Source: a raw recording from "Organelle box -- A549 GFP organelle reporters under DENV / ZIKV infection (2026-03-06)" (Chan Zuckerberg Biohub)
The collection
Live A549 human lung adenocarcinoma cells, each well carrying one GFP-tagged organelle marker (MAP4, TOMM70, VPS35, ATG101, ATP1B3 or PEX3), were imaged in 3D every 6 h on a spinning-disk confocal in two uninfected wells, a Dengue-virus well and a Zika-virus well. The ATP1B3 set has 18 uninfected, 9 Dengue and 9 Zika fields.

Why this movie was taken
It is one uninfected control field (well A5), for comparison with infected wells; it was not chosen for what it shows. Left panel: GFP-tagged ATP1B3, a plasma membrane marker, as a maximum projection that may not span the cells' whole depth. Right panel: label-free phase of the same field, one plane, reconstructed from brightfield. Only 4 frames, at 0, 6, 12 and 18 h after the first; cells can move, divide or detach unseen between them. Scale 0.353 µm per pixel. Fluorescence is reduced in size and shown at gamma 0.7 with fixed contrast; the brightest parts can saturate. Bleaching, drift and focus are uncorrected. Predicted nucleus and membrane channels are not shown.

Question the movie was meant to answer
Without virus, do the distribution and brightness of ATP1B3 and the shape, number and arrangement of the cells change over 18 h, and if so how?

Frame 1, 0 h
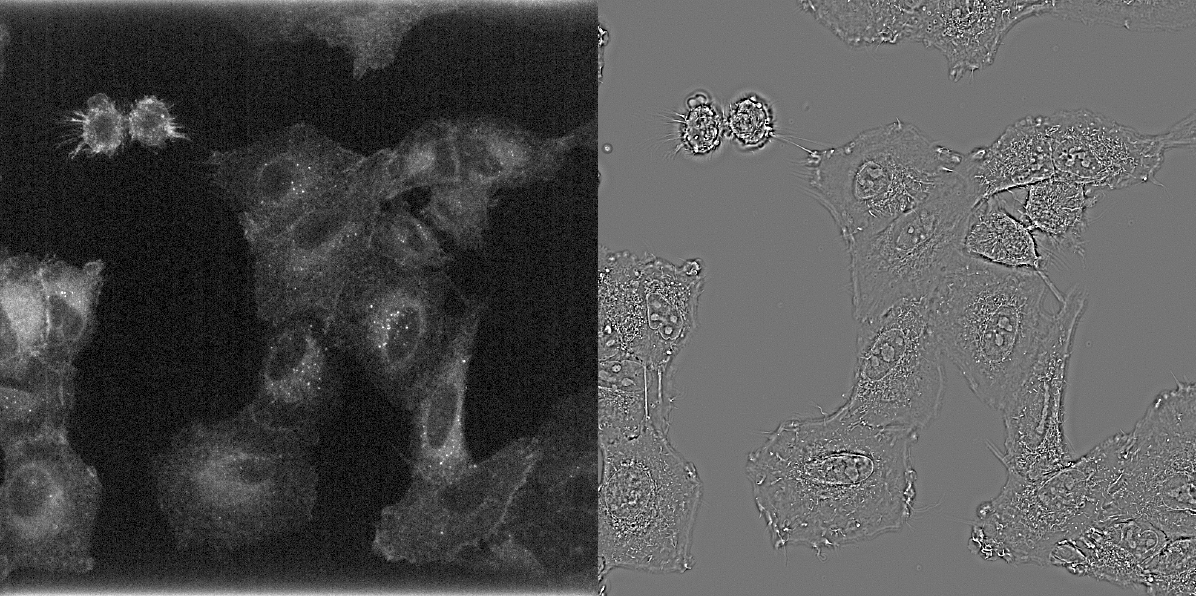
These A549 cells, an epithelial line from a lung adenocarcinoma, carry GFP on ATP1B3, the β3 subunit of the Na⁺/K⁺-ATPase. From other work, β subunits pair with the catalytic α subunit in the ER, pass through the Golgi and escort the pump to the plasma membrane, where it exports three Na⁺ for every two K⁺ imported; endocytosis then recycles or degrades it. Without virus, this field asks how much pump distribution and cell arrangement shift through growth and migration alone.

The culture is subconfluent: mostly flat, well-spread cells form loose islands, with ruffled or spiky free edges facing open substrate. ATP1B3 is faint across their thin sheets and stronger along some cell contacts, where membranes stand upright and overlap in projection. Many cells also hold it around the nucleus and in bright puncta, probably ER/Golgi and endosomes or lysosomes. The brighter cells at the left-hand island may be thicker or express more.

Two small, round, touching cells are probably daughters finishing division. ATP1B3 outlines their surfaces and the spikes on their outer sides, likely retraction fibres still anchored to the substrate. Their brightness fits membrane gathered into a compact, folded surface, without requiring more pump. Whether they respread will test this reading.

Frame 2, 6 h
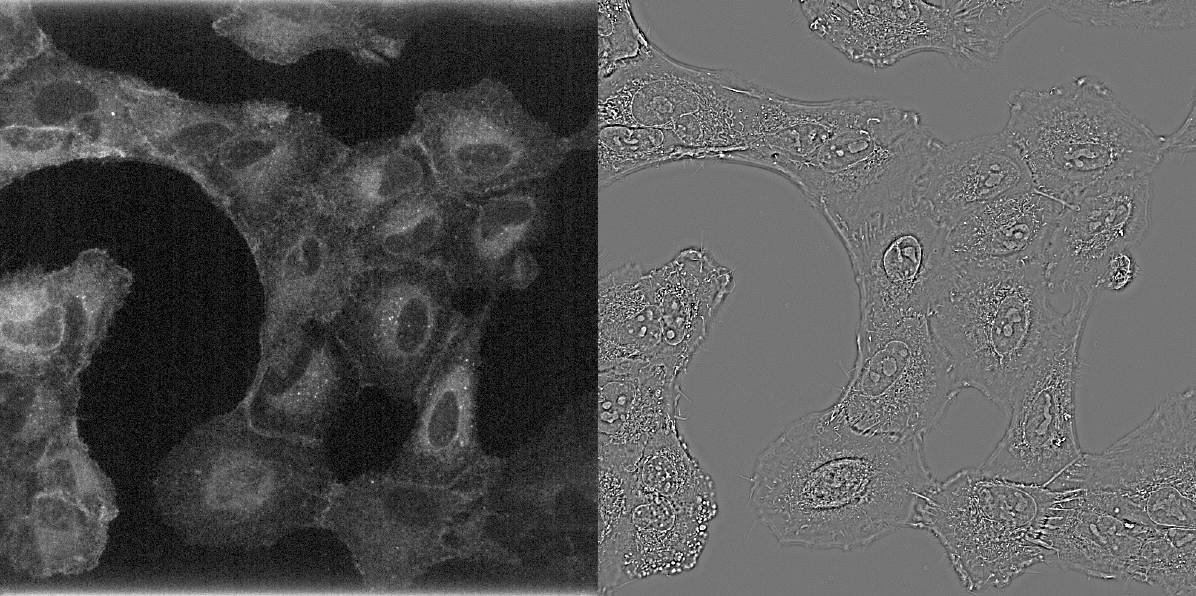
The uninfected cells have spread and joined up, turning loose islands into a more continuous network: open substrate falls from about 38% to 28% of the field. Flat cells now occupy the site of the round pair and bridge to the central island. This fits the daughters respreading, and their bright, compact ATP1B3 outline giving way to a dimmer sheet, but the 6 h gap hides their identities and other cells may have crawled in from outside the field.

A second division probably occurred in the lower left island. Where one cell had a large nucleus about 17 µm across, two compact cells now have smaller nuclei of about 13–15 µm. ATP1B3 lines the contact between them and vesicle-like blebs crowd their free edge, as if they are still respreading.

The bridge borders open substrate with a smooth concave edge, rimmed by ATP1B3. Such arcs usually form where actomyosin tension pulls an edge between anchored points; the rim is probably folded or upright membrane. Below the central island, neighbouring cells have made contact, enclosing a gap of about 700 µm², and the compact cells of the island have flattened.

ATP1B3 remains at contacts and around nuclei, but bright puncta have fallen to about half their density. Altered endosomal traffic or focus could explain that; bleaching fits poorly, since mean signal over the cells rose by about a quarter. A small round body beside the island may be a fragment or dying cell.

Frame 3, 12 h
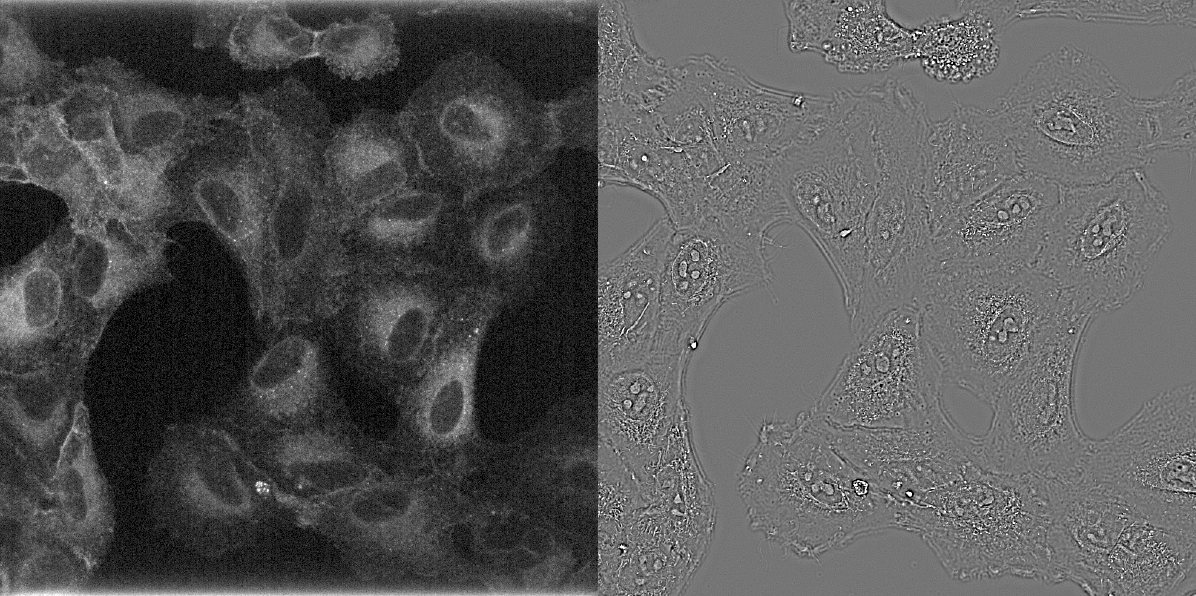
The uninfected cells keep closing open substrate: the left island has met the upper bridge, so the inlet between them is now split into a small pocket and a larger gap. Its far wall remains concave, but at the join the edge is ragged with fine projections, suggesting that protrusion and new adhesion have overtaken the tensioned arc there. ATP1B3 marks several contacts among the crowded cells near this join, probably where membranes are apposed or overlap. The small enclosed gap has also narrowed as thin cell sheets extended around it.

At the upper edge, two compact cells meet at a narrow, ATP1B3-rich neck. They may be daughters late in division, but migrating neighbours could look similar.

ATP1B3 still surrounds many nuclei. The cell beside the small gap has fewer puncta but a bright perinuclear haze, so redistribution or focus is possible. The round body beside the island is gone; a bright, refractile cluster on the lower cells may be debris, perhaps engulfed.

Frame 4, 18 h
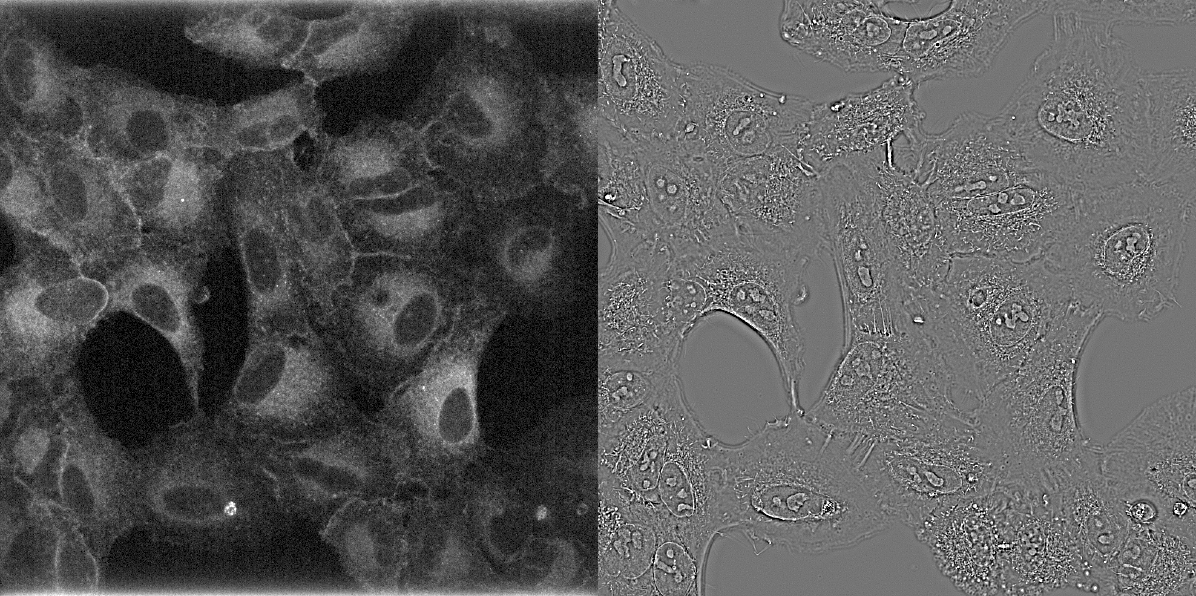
The uninfected cells are still turning open substrate into shared contacts, and only about 15% of the field remains open. The inlet is now crossed by a cell of the left island, stretched into a tapered process that reaches the flat cells below and leaves a rounded hole and a narrow slit. Its smooth concave side, rimmed by ATP1B3, fits actomyosin tension between the new anchor points. Thin sheets have spread over most of the small enclosed gap, leaving a remnant of roughly 100 µm², and the left pocket has nearly closed.

At the upper edge, the compact pair has flattened into two cells sharing an ATP1B3-lined contact where the neck was, strengthening the reading of daughters respreading after division. They also now touch the bridge. Along the lower free edge, two compact, granular cells lie side by side where flatter cells were before. A short refractile rod between them, about 5 µm long, may be a midbody, so this is probably another recent division.

ATP1B3 traces longer contacts among crowded neighbours but keeps a perinuclear haze, often on one side of the nucleus, as expected for an ER/Golgi pool. Puncta remain sparse. The bright cluster now sits against a lower cell's nucleus without its sharp refractile outline, so it may be engulfed. Two new small, round refractile bodies to its right, one with strong ATP1B3 signal, may be cell fragments or dying cells.

Over 18 h, arrangement changed most. Mean ATP1B3 signal over the cells rose by about a third and puncta thinned, with no widespread rounding or loss.

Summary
A549 cells spread, crawl and divide while ATP1B3, with its catalytic α partner, supports the Na⁺/K⁺ pump at their surface and passes through internal membranes. At 0 h, loose islands surround open substrate, and a round pair with ATP1B3-rich, spiky surfaces is probably completing division. By 6 h, flat cells occupy that site and bridge to the central island along a smooth, probably tensioned edge, while one cell of the lower left island has apparently become two compact, blebbing cells with an ATP1B3-lined contact. By 12 h, the left island has joined the bridge, and a compact pair at the upper edge shares a narrow, ATP1B3-rich neck. By 18 h, that pair has flattened along a common contact, supporting division and respreading. Another compact pair, joined by a possible midbody, lies at the lower edge, and a stretched cell crosses the inlet. The small gap below the central island, enclosed by 6 h, shrinks from about 700 to 400 to 100 µm² and is not quite closed at 18 h. ATP1B3 remains in thin sheets, contacts and a perinuclear pool throughout. Contacts become longer as cells crowd, while puncta, prominent at 0 h, become sparser.

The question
Partly answered. Without virus, cell arrangement changes strongly: islands become a nearly continuous network, open substrate falls from about 38% to 15% of the field, and cells in view rise by eye from about twenty to around thirty. Division and entry from outside probably both contribute, but their shares are unknown. Most cells stay flat; rounding is limited to presumed dividing pairs, a small body at 6 h and two more at 18 h. ATP1B3 changes more modestly. Mean signal over cell-covered area, above background and without the round pair, rises by about a third, mostly by 6 h. It also rises in three other uninfected fields from both control wells, by roughly 10% to 50%, so bleaching does not dominate. Crowding, thicker cells, incoming brighter cells, more ATP1B3 or a change in illumination could each contribute. Punctum density falls to about a third and also falls in those fields. Focus and projection depth still limit firm conclusions, and fields within one well are not independent.

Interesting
1. ATP1B3 puncta thin out after 0 h while perinuclear haze persists or brightens. The same decline appears in three other uninfected fields, and the one Dengue-well and one Zika-well field checked also end below their 0 h level, so virus is not needed. Endosomal or lysosomal traffic may change with density, time in culture or recovery from handling before filming. Confidence is good that detected puncta decline and low for the cause, since focus or projection depth could differ at 0 h. Test with full-depth stacks, Rab11 and LAMP1 markers, and different seeding densities.

2. A bright, refractile cluster sits on a lower cell at 12 h; by 18 h it lies against a nucleus and has lost its sharp refractile outline. It may be an engulfed cell remnant, with its signal coming from another cell's ATP1B3-GFP or autofluorescence. Confidence is moderate that it stays cell-associated, low to moderate that it is inside. Test with z-sections, a pH-sensitive dye and unlabelled cells.

3. A central cell at 18 h shows a small, round, ATP1B3-poor body beside its large nucleus, not evident there at 12 h. It could be a vacuole, an extra or fragmented nucleus, or an overlapping neighbour. Confidence is low. Test with a DNA stain, lamin labelling and imaging every few minutes.

